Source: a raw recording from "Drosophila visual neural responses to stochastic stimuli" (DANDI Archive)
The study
The authors image neurons of the motion-detection circuit in the optic lobe of living Drosophila by two-photon microscopy during visual stimulation. They alter ion channel expression in single cell types to ask how input timing relates to the speed tuning of the direction-selective cells T4 (light edges) and T5 (dark edges).

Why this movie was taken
It is one recording of many, not chosen for what it shows. By its label (T4T5_GC6f_CT1) it is a genetic control: a female carrying the driver for the amacrine cell CT1 without manipulation. T4 and T5 express GCaMP6f, brighter as calcium rises (930 nm excitation). Left: fluorescence, fixed contrast. Right: dF/F against each pixel's 25th percentile in the clip, about -47% (black) to +351% (white), dim pixels damped. 195 frames, 0 to 59.69 s, about 0.31 s apart, each averaging 4 raw frames; times assume 13 Hz (the series header says 3 Hz). It covers raw frames 1-780 of 12762. Stimulus identity and times are not stored; scale and orientation are unknown. Frames appear already motion-corrected, so black margins and jumps can occur; 3 raw frames were moved back. 1 px smoothing. Horizontal stripes or uniform flicker are probably stray stimulus light.

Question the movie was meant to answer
Does calcium in T4 and T5 change during this session in a control fly, and if so where and when?

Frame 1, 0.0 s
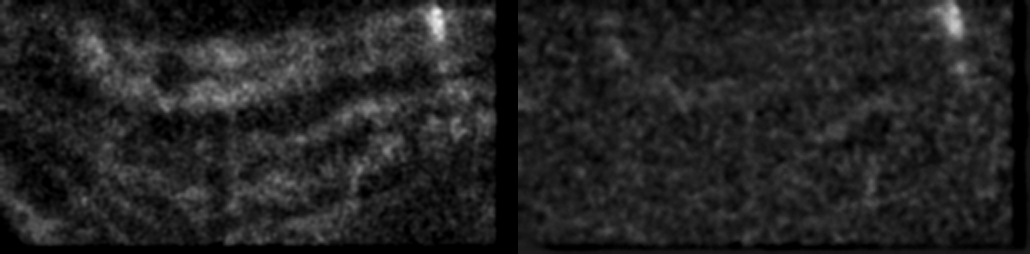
T4 and T5 are the fly's first direction-selective motion neurons. From other work, T4 dendrites in the medulla compare differently timed inputs about light edges, and T5 dendrites in the lobula do the same for dark edges. The amacrine cell CT1 contacts both dendrite types and is thought to supply delayed inhibition. Four subtypes of each cell, tuned to four directions, send axons to four stacked lobula plate layers, so motion in one direction should raise calcium mainly in one layer. The study asks how input timing sets speed tuning; in this control CT1 is unmanipulated, so any responses should reflect the normal circuit.

The GCaMP-expressing neurites form several curved, roughly parallel bands separated by dimmer gaps. These are probably lobula plate layers of axon terminals, though without known orientation I cannot assign directions or exclude dendritic layers. T4 and T5 also share one indicator, so brightness alone cannot separate them.

Most of the population is near its resting calcium: the bands are visible in raw fluorescence but barely exceed baseline in dF/F. The exception is a small cluster of neurites at one end of the uppermost band, already strongly elevated, with a weaker spot just beneath. That suggests local activity, perhaps a few columns seeing motion or firing spontaneously; one frame cannot tell which.

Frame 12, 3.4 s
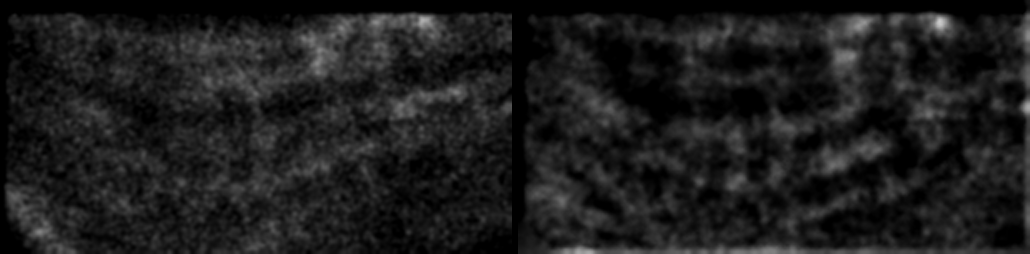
T4 and T5 neurites fire in brief, local bursts, and different bands do so at different moments. The active cluster in the uppermost band recruits its neighbours by 0.6 s, when a loop of neurites at that end and a weaker patch farther along the same band rise together. The loop peaks at about 0.9 s; both then fade over the next two seconds, though the loop is still somewhat raised at 2.8 s. A pair of spots in the next band is raised from 1.2 to 2.2 s. An isolated spot deeper in the stack appears at 1.8 s, sharpens at 2.2 s and by 2.8 s has dimmed and spread without reaching baseline.

If the bands are lobula plate layers, this staggering would fit differently tuned subtypes being driven in turn by local motion. Without stimulus times, spontaneous activity fits as well. The fades of a second or more are compatible with calcium clearance plus GCaMP6f's own decay.

At 3.1 to 3.4 s all bands dim, blur and shift together, so the tissue probably moved; the striped dF/F pattern there should not be read as calcium.

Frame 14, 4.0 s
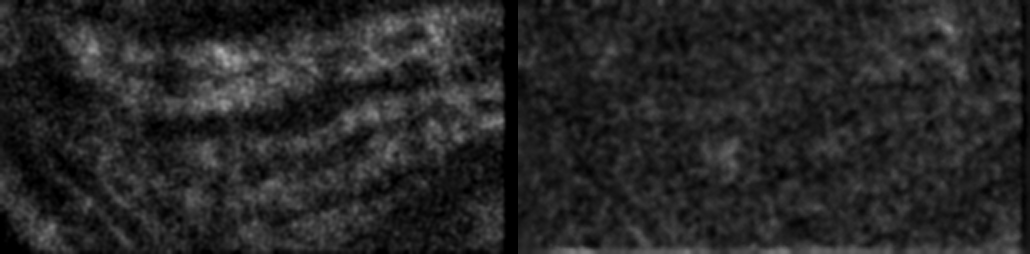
The T4 and T5 population is back near resting calcium, and the disturbance at 3.4 s was movement rather than a neural response. By 3.7 s the bands have largely regained their brightness, though still blurred, and by 4.0 s they are sharp again while the striped dF/F pattern has gone. Calcium falling across whole layers would have dimmed the neurites without blurring or displacing them. The brain probably shifted within or out of the imaging plane, perhaps as the fly moved, but the cause is not visible.

Against this quiet background, two sites stay weakly raised at 4.0 s, and both were active before the movement. The compact patch deep in the stack lies where the isolated spot appeared at 1.8 s, so the same few terminals are probably still active, or active again. The neurites at the end of the uppermost band are on the tail of the burst that began at 0.0 s. The movement hid both sites for under a second, so continuous decay cannot be told from a second weak burst.

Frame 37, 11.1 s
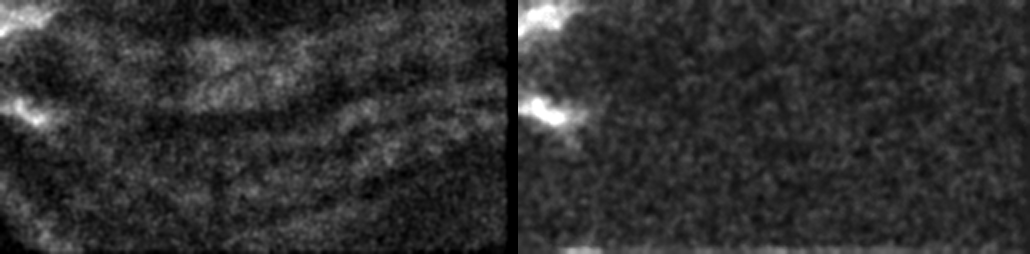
T4 and T5 activity has moved to the opposite end of the bands from where it began, and is now strong but very local. The weak sites of 4.0 s are quiet by 5.2 s. Between 6.5 and 7.1 s the tissue moves again, displacing and blurring the bands; that striped dF/F is not calcium.

From about 7.7 s neurites beyond this end of the uppermost band brighten, and by 8.0 s a patch within the band rises with a thin process that runs from it across the gap to deeper neurites. The process could be the axon supplying the patch or a cell-body fibre, since T4 cell-body fibres cross all lobula plate strata [PMC6797552]. Patch and process fade by 9.5 s, while the outer cluster stays raised for more than three seconds. At 10.8 s a second cluster lights up beneath it and is intense at 11.1 s, while the main bands remain near rest.

An even glow, equally strong in unlabelled tissue, starts to climb from about 8 s and is still rising. It is probably stray light from the stimulus display. The same glow rises at the same time in three other control flies, and each of these also shows local activity beginning at about 8 s. Local visual drive is therefore more likely than spontaneous firing, and confinement to a few sites argues against one subtype being driven across the whole visual field.

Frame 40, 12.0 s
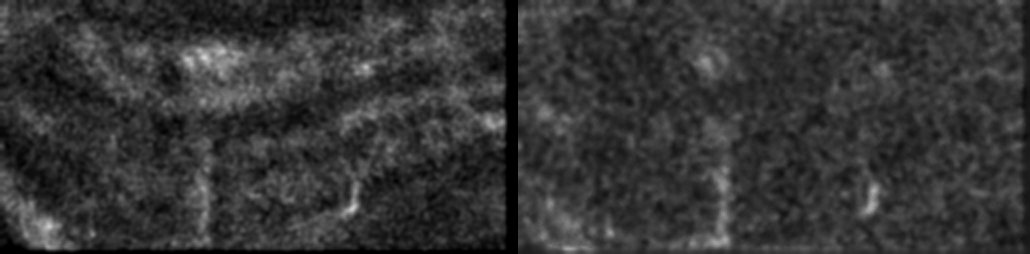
The T4 and T5 burst at the end of the bands ends as activity appears in other neurites deeper in the stack. Both intense clusters lose more than half their signal between 11.1 and 11.4 s and are close to baseline by 12.0 s. Such a fall is compatible with firing having stopped and GCaMP6f decaying.

Two thin processes rise instead: a short hooked one is visible by 11.7 s, and a longer one crossing the deeper bands is faint then and clear by 12.0 s. The bands barely change position between those frames, so rising calcium explains this better than movement. These are probably single axons, cell-body fibres or small bundles. A patch in the uppermost band brightens roughly in line with the longer process, perhaps its terminals, but no continuous link is visible. Labelled tissue at the deep corner, beyond the bands, rises at 12.0 s as well.

The even stray light over the field climbs quickly through this second, and three other control flies produce strong local bursts in the same phase of its rise. The handover from one group of cells to another therefore probably follows a changing visual stimulus as it reaches different parts of the visual field. Most of each band remains near rest.

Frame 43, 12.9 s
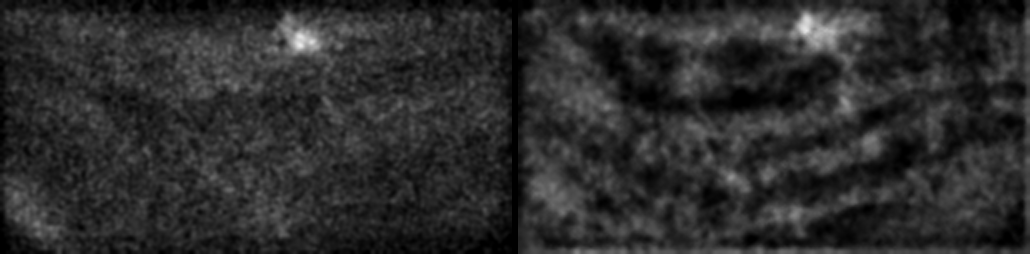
The T4 and T5 burst passes from the thin processes to patches in the uppermost band, then decays before the tissue moves again. By 12.3 s the longer process has weakened, while the patch in the uppermost band broadens. The two are therefore not closely matched in time, though terminals could simply outlast their axon. The hooked process lights up over a longer stretch, pointing toward a small ring of raised neurites in the uppermost band. This is probably an axon and its terminal arbor, but the gap between them is barely labelled. All these signals weaken by 12.6 s, compatible with calcium clearance.

At 12.9 s the bands blur and dim together, so their striped dF/F reflects movement. An intense cluster appears just beyond the uppermost band, where little was labelled before. It is brighter in raw fluorescence than any structure seen at rest in this plane, and T4 and T5 in three other control flies burst strongly at the same moment of the stray-light rise. The cluster is therefore probably active cells, although the movement may have brought them from another depth into the plane.

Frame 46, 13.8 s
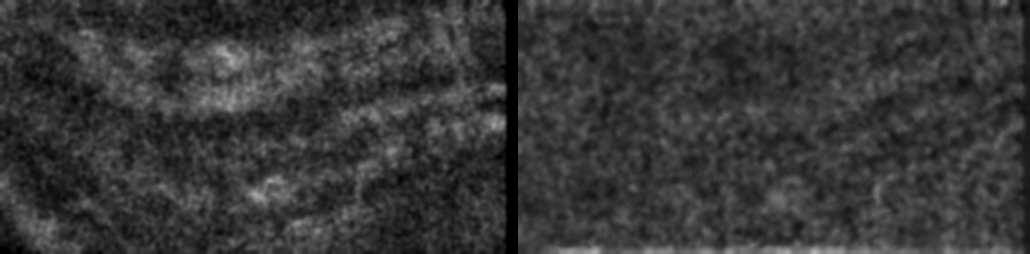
The T4 and T5 population returns to near-resting calcium as the tissue comes back into place. The intense cluster of 12.9 s tightens into an arch at 13.2 s while the bands are still blurred, then is gone by 13.5 s, just as the bands reappear. It was probably a real response: it outshone any resting structure in this plane, and other control flies burst at this same moment and were also fading by about 13.5 s. GCaMP6f signals can decay at 1 to 5 per second [PMC5138832], so calcium clearance could account for much of the drop. Its complete loss within one 0.3 s step, timed with the return of the bands, suggests that the active cells also left the plane. The movement coincides with a strong visual response, so the fly may have moved in reaction to the stimulus, but the movie does not show its behaviour.

By 13.8 s the bands are sharp, and no layer is raised as a whole. The slight lift of dF/F everywhere is stray light, which has reached its highest level. A short thin process among the deeper bands stays faintly elevated at 13.5 and 13.8 s, probably an axon or small bundle with a little residual activity.

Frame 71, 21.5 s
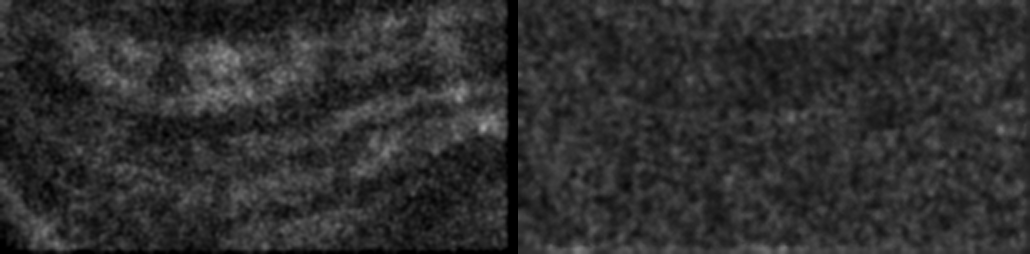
The T4 and T5 population stays near resting calcium for almost eight seconds, the longest quiet stretch so far. The faint thin process of 13.8 s is no longer distinct by 15.1 s, and no layer or cluster of terminals rises clearly at any moment of this interval. The bands stay visible because the indicator has resting fluorescence, not because the cells are firing.

A bright patch deep in the stack persists at 15.1 s but is missing from 16.3 s onward. Its dF/F was only weakly raised, and the neighbouring bands change slightly in outline, so a small shift in depth probably explains this better than a calcium drop.

The lull matches a particular state of the stimulus. The even stray light, which lifts dF/F over labelled and unlabelled tissue alike, is held near its maximum until it begins to decline at about 21 s. The same bright plateau occurs in three other control flies, which are also mostly quiet in it. A bright display that is steady or lacks local moving edges would leave T4 and T5 silent, since they respond to moving light and dark edges and not to brightness itself. This is an inference, because the display is not recorded.

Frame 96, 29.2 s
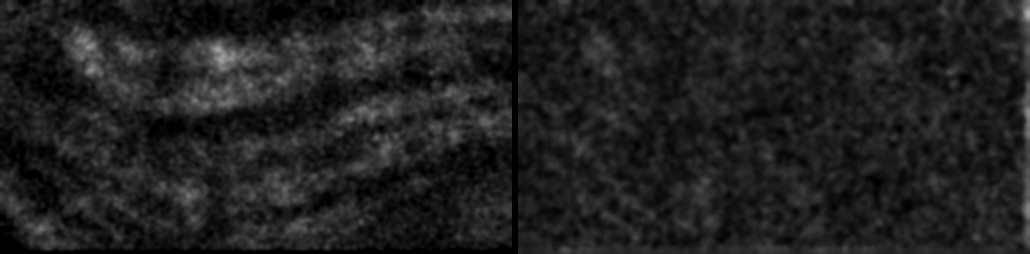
T4 and T5 break their silence with a local response along the outer edge of the uppermost band, soon after the stimulus light falls. The even stray light drops steeply from about 21.5 s and nears its low level by 25 s. The cells are still near rest at 24.3 s. A patch of neurites at the outer edge then rises at 24.6 s and peaks at 24.9 s, while a hooked process in the deeper bands lights up beside it. The inner part of the band barely changes, so the active terminals probably belong to one sublayer, perhaps one direction-tuned subtype in a few neighbouring columns.

The patch halves by 25.2 s, then rises again to a smaller second peak at 26.8 s and stays above baseline until about 28.3 s. A single calcium transient would not do this, so the input was repeated or continued. Neurites at one end of the same band join from about 26.5 s and peak at 27.7 s. At 28.0 to 28.3 s, as the patch fades, two short processes flare in a deeper band and then disappear.

By 29.2 s most activity has subsided. Falling light would fit dark edges crossing the display and hence T5, but T4 and T5 share one indicator here, so this is only a guess.

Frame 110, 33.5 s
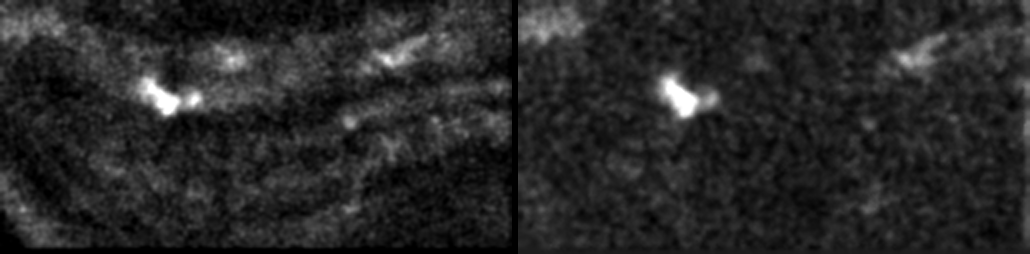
T4 and T5 fall quiet again, then produce one of the strongest local responses so far. From 29.8 to 31.7 s the layers stay near resting calcium; at 32.0 to 32.6 s the deep corner and a few spots among deeper neurites rise weakly. From 32.3 s neurites beyond one end of the uppermost band brighten, and they stay strongly raised through 33.5 s. These are the neurites that became active at 7.7 s, about 24.5 s earlier, when the stray light last began to rise; it is again at its low level. A return of the same cells at the same phase is hard to explain by spontaneous firing and points to a repeated visual stimulus.

A compact cluster on the band's inner edge then goes from near baseline at 32.9 s to intense at 33.2 s and saturating at 33.5 s, with a smaller spot beside it. An elongated patch rises farther along the band at 33.5 s. The cluster is probably the terminals of one or a few cells firing together. It lies on the inner edge, whereas the 25–28 s response followed the outer edge, which would fit different sublayers and perhaps different direction tuning. The bands remain recognisable, unlike at 12.9 s, so a calcium rise is the likelier explanation. Most of each layer stays at rest, which argues against uniform full-field drive.

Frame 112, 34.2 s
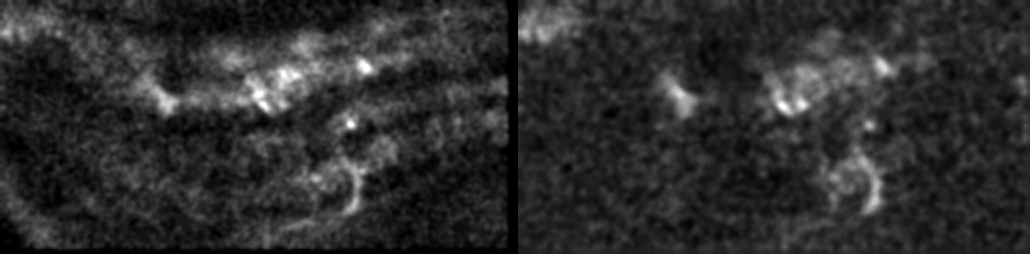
T4 and T5 activity spreads along the uppermost band and into deeper neurites, while the intense cluster of 33.5 s weakens. That cluster drops out of saturation at 33.8 s but holds most of its peak brightness through 34.2 s over a smaller area, so its cells are probably still active or their calcium is only starting to clear. The neurites beyond the band's end also remain raised.

Farther along the same band, the elongated patch of 33.5 s extends at 33.8 s; by 34.2 s activity has moved inward to a broad stretch, with two intense spots on its inner edge and a compact spot beyond. Below it, a thin curved process emerges from near baseline at 33.8 s, then strengthens alongside a small tuft of neurites, probably an axon and part of its arbor. A patch in the band between flares briefly and shrinks to a spot.

Activity in several bands over a similar stretch could mean that differently tuned cells viewing neighbouring parts of the visual field are recruited together. The stray light is beginning to climb again, and T4 and T5 in two other flies with the same genotype are also becoming more active at this moment, so a visual cause is likely.

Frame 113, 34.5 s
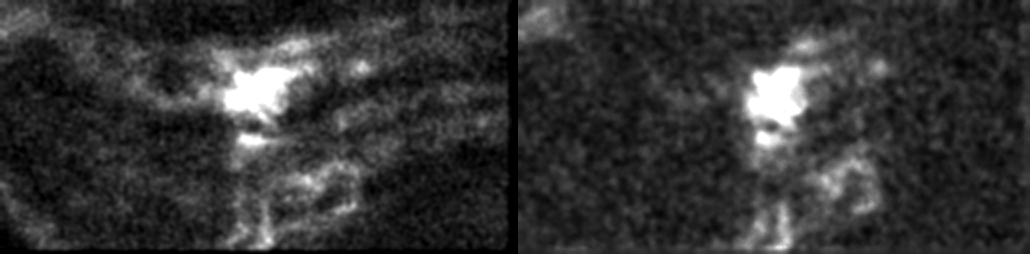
T4 and T5 activity in the uppermost band concentrates into the strongest response so far, while its surroundings quieten. Within 0.3 s, the neurites around the two intense spots of 34.2 s become one dense cluster spanning much of the band's depth and saturating the dF/F scale. So fast a rise is compatible with a burst of firing reported by GCaMP6f, and the cluster is probably the terminals of a few neighbouring cells firing together.

A separate intense spot appears just beneath it, and two thin processes rise among the deeper neurites roughly in line. These may be axons supplying the same region, but no continuous link is visible. Meanwhile the rest of the raised stretch, the compact spot beyond it and the remnant of the 33.5 s cluster fall toward baseline, and the curved process looks more like a loop. The resting bands on either side keep their position and outline, so calcium explains these changes better than movement.

The burst is almost certainly visually driven. In two other flies with the same genotype the largest response of the first minute also comes at 34.5 s, likewise in a compact cluster of neurites, as the stray light climbs. Its timing therefore belongs to the stimulus, while the small group of cells that responds fits a local feature in the visual field.

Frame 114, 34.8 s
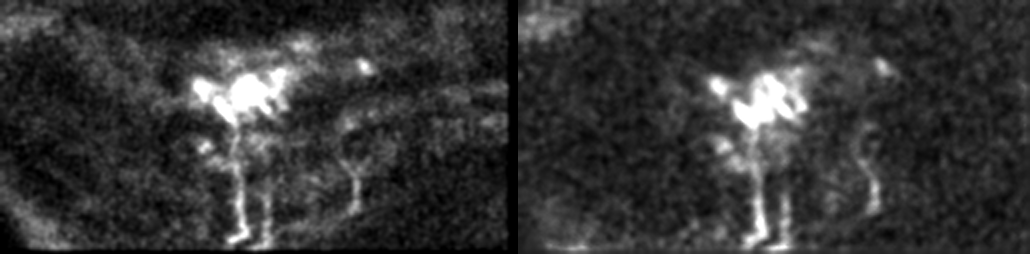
A few T4 or T5 cells now appear active along both a fibre and their terminals. One thin process runs almost continuously from the deep edge of the field, across the deeper bands, into the intense cluster in the uppermost band. The link that was not visible at 34.5 s now supports reading these as an axon and its arbor. A second process runs parallel to it but fades before reaching the cluster; it could be another axon or a cell-body fibre, since T4 cell-body fibres cross all lobula plate strata and can run beside the axons [PMC6797552].

The cluster still saturates dF/F in places but resolves into separate oblique branches, probably neighbouring terminals, with a new intense spot beside it. The spot just beneath it is gone, and two weaker ones appear to one side. The loop of deeper neurites has given way to a single curved process.

The resting parts of the bands hold their position and outline across these frames. The new shapes therefore probably show calcium passing from some cells to others within 0.3 s, as a moving feature would do, although a small local change in depth cannot be excluded.

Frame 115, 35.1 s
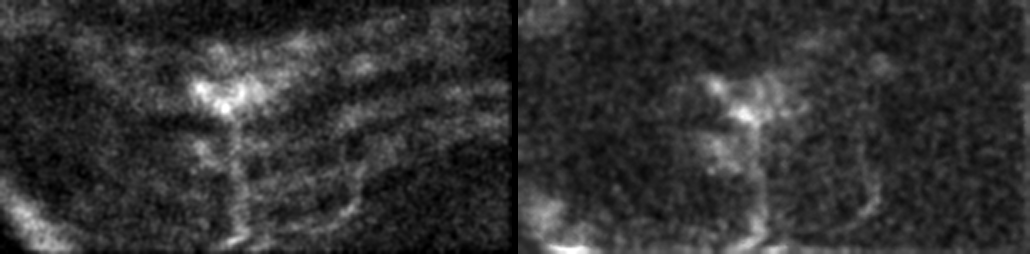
The strongest T4 and T5 burst is ending. The terminal cluster in the uppermost band, which saturated dF/F at 34.8 s, loses most of its signal within 0.3 s, leaving a small focus where the axon enters and a weaker spot to one side. The axon dims too but can still be followed into that focus, which supports reading axon and arbor as one unit. Its parallel neighbour is barely visible. Firing has probably stopped or slowed, leaving calcium clearance and GCaMP6f decay; the resting bands have not moved, so loss of the branches from the plane is unlikely to be the main cause.

Meanwhile, labelled tissue at the deep corner, beyond the bands, rises strongly in dF/F, having started at 34.8 s. This is probably activity rather than movement: the same corner rose at 12.0 s, and in two other flies of this genotype a labelled strip at the edge of the field, joined to the terminal cluster by thin fibres, brightens in the same second. The strip may be a dendritic layer or cell-body region of the active cells, but one plane cannot identify it.

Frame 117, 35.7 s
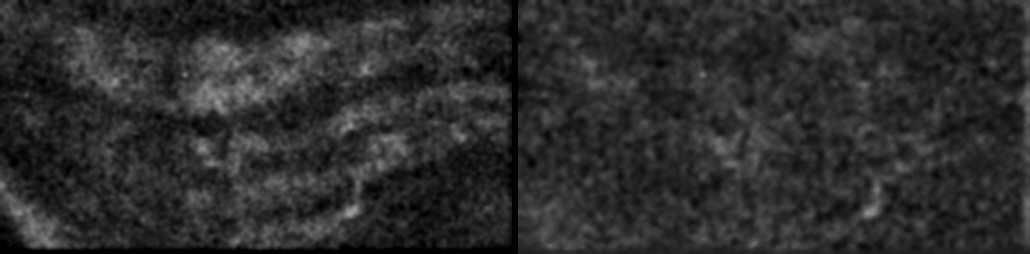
The T4 and T5 burst is over, and most of the population is back near resting calcium. By 35.4 s the active terminals have shrunk to two spots on the inner edge of the uppermost band, still joined to the thinning axon. By 35.7 s spots and axon are both gone from dF/F. The band itself remains clearly visible at its resting fluorescence, so tissue at this site has not simply left the plane. Falling calcium is therefore the likelier cause, and the decline from saturation to baseline over about 0.9 s is compatible with clearance plus GCaMP6f decay.

The deep corner follows the same course a moment later, falling by about two thirds from 35.1 to 35.7 s while its tissue stays visible. By the same reasoning this is a decaying calcium signal. One short hooked process at the deep edge remains weakly raised throughout, probably an axon segment with its own lingering calcium. It lights up at the place where a hooked process was active at 12.0 and 25 s, so it is probably the same fibre, and its outlasting the main axon suggests a separate cell.

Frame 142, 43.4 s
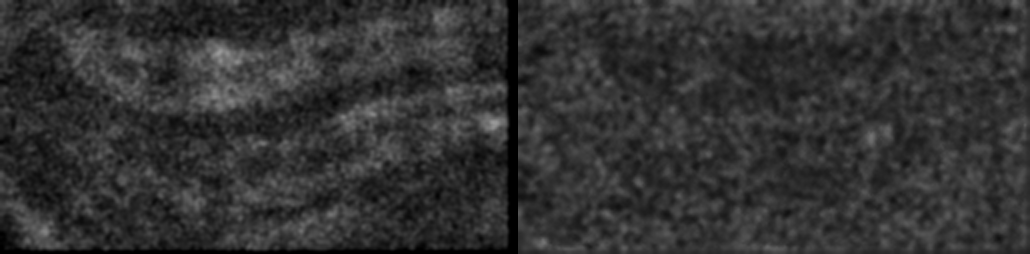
T4 and T5 give one last set of local responses and then settle into a second long lull. At 36.0 s the hooked process brightens again and a compact spot flares among the deeper bands, near the two weaker spots that flanked the axon at 34.8 s; by 36.6 s an oblique process is raised there. At 36.6 s a pair of patches also rises at the far end of the bands, one beyond the uppermost band and one beneath it, in the same two places that were intense at 11.1 s. By about 37 s all of these are near baseline.

From then to 43.4 s calcium stays near rest in every band at all moments, apart from faint fluctuations. The uppermost band, site of the strongest burst, keeps its resting fluorescence with no sustained elevation, so the burst left no lasting calcium change that this recording can resolve. At 43.4 s a small pair of spots in a deeper band rises weakly, too briefly to call a response.

The even stray light climbs until about 39 s and then holds its high plateau, just as in the first lull. T4 and T5 are therefore again silent while the display is probably bright and without effective local motion.

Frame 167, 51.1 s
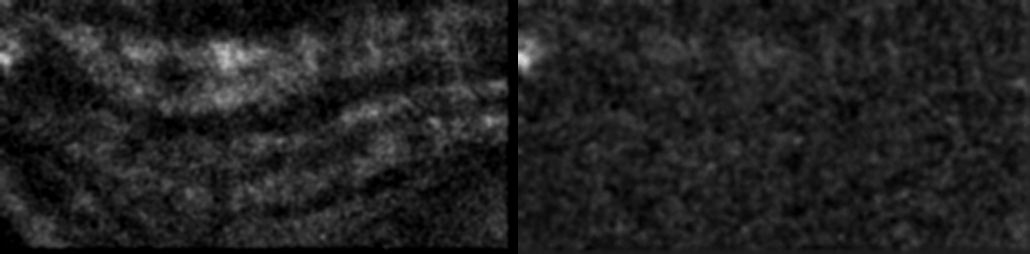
T4 and T5 leave their second lull with a brief local response in the uppermost band, then become active beyond one end of it. The pair of spots at 43.4 s is absent by 44.6 s. At 46.5 s a single spot on the band's inner edge lights up; by 46.8 s it has grown into a patch along that edge, which peaks at 47.1 s while the outer part changes less. A thin process rises beneath the patch with it and points into it across a short gap, probably the axon supplying these terminals, and by 47.4 s two roughly parallel processes are visible. All are near baseline by about 48.0 s, compatible with a short burst followed by calcium clearance and GCaMP6f decay.

Beyond the band's end a cluster rises weakly at 48.6 to 49.2 s, then strongly within one frame at 50.2 s, and is still raised at 51.1 s.

The even stray light declines slowly through 46 s, falls faster from then on and reaches its low level by about 50 s, darkening the dF/F background in labelled and unlabelled tissue alike. The burst at 46.5 s therefore comes as the display dims, and three other control flies also show local activity at about 47 s. Falling light ended the first lull too, so T4 and T5 probably respond to a change in the stimulus at the end of its bright phase.

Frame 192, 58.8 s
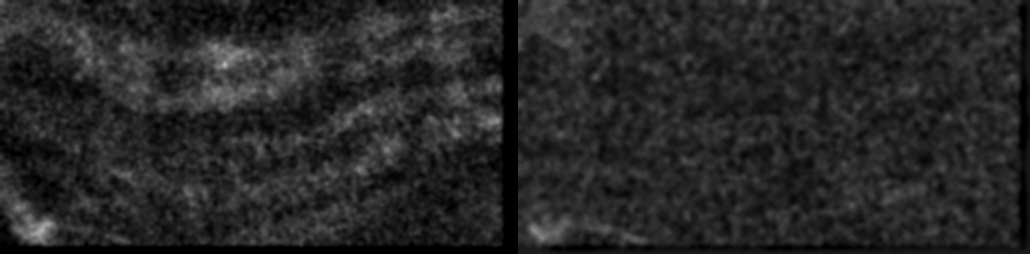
T4 and T5 continue with brief, local responses in a mostly resting population. The cluster beyond the end of the uppermost band is gone by 52.3 s. A small forked process just beneath the middle of that band rises from 51.4 s and is strong by 51.7 s; it dips at 52.3 s, recovers, and is near baseline by 54.5 s. This is probably a branching axon or small arbor active for about three seconds, with at least two episodes of input.

Neurites beyond the band's end rise from 56.3 s, peak over a broad patch at 57.2 s and have faded by 58.8 s. These are the neurites that were active from 7.7 s and from 32.3 s, so the same cells have now responded three times at intervals of about 24 s. The stray light begins to climb at about 57 s, as it did around each earlier response, so the repetition points to a recurring visual stimulus. The deep corner brightens from about 56.6 s and stays raised, joined at 58.8 s by a thin process along the deep edge. The bands keep their position and outline, so calcium explains this better than a depth shift.

No whole layer was recruited at any moment, so sustained full-field drive of one subtype did not occur in this plane.

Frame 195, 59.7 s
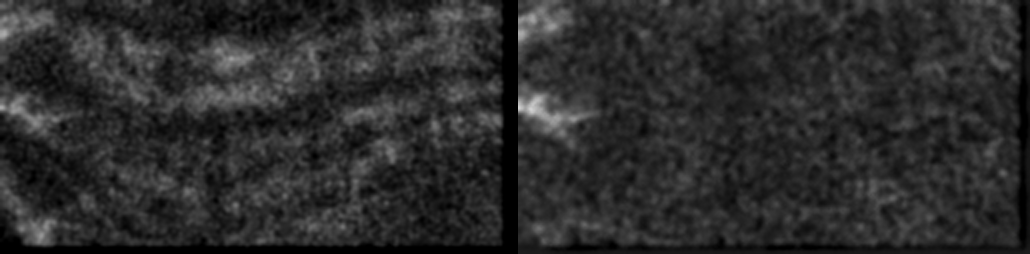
T4 and T5 finish this clip with a new local burst, so the fade at 58.8 s was not the end of activity. Calcium first falls in the deep corner: the tissue there stays visible, but its signal drops by more than a third by 59.1 s and further by 59.4 s.

At 59.4 s two separate patches of neurites at that same end of the bands become strongly raised. Both persist at 59.7 s, when the lower one resolves into branches with a thin process pointing along the bands. These are probably neighbouring arbors firing together, perhaps in different layers. They occupy the same two places as the pair that was intense at 11.1 s, and the order is the same: the outer neurites respond first and the lower patch joins about three seconds later. The main bands barely shift, which favours calcium over tissue slipping into view.

A weaker spot among deeper neurites appears only at 59.4 s. The stray light is climbing, as it was at 10.8 s. This control circuit therefore shows local, few-cell activity that recurs with the phase of the display light, which makes visual drive much more likely than spontaneous firing. What the display showed, and whether T4 or T5 answered it, remains unknown.

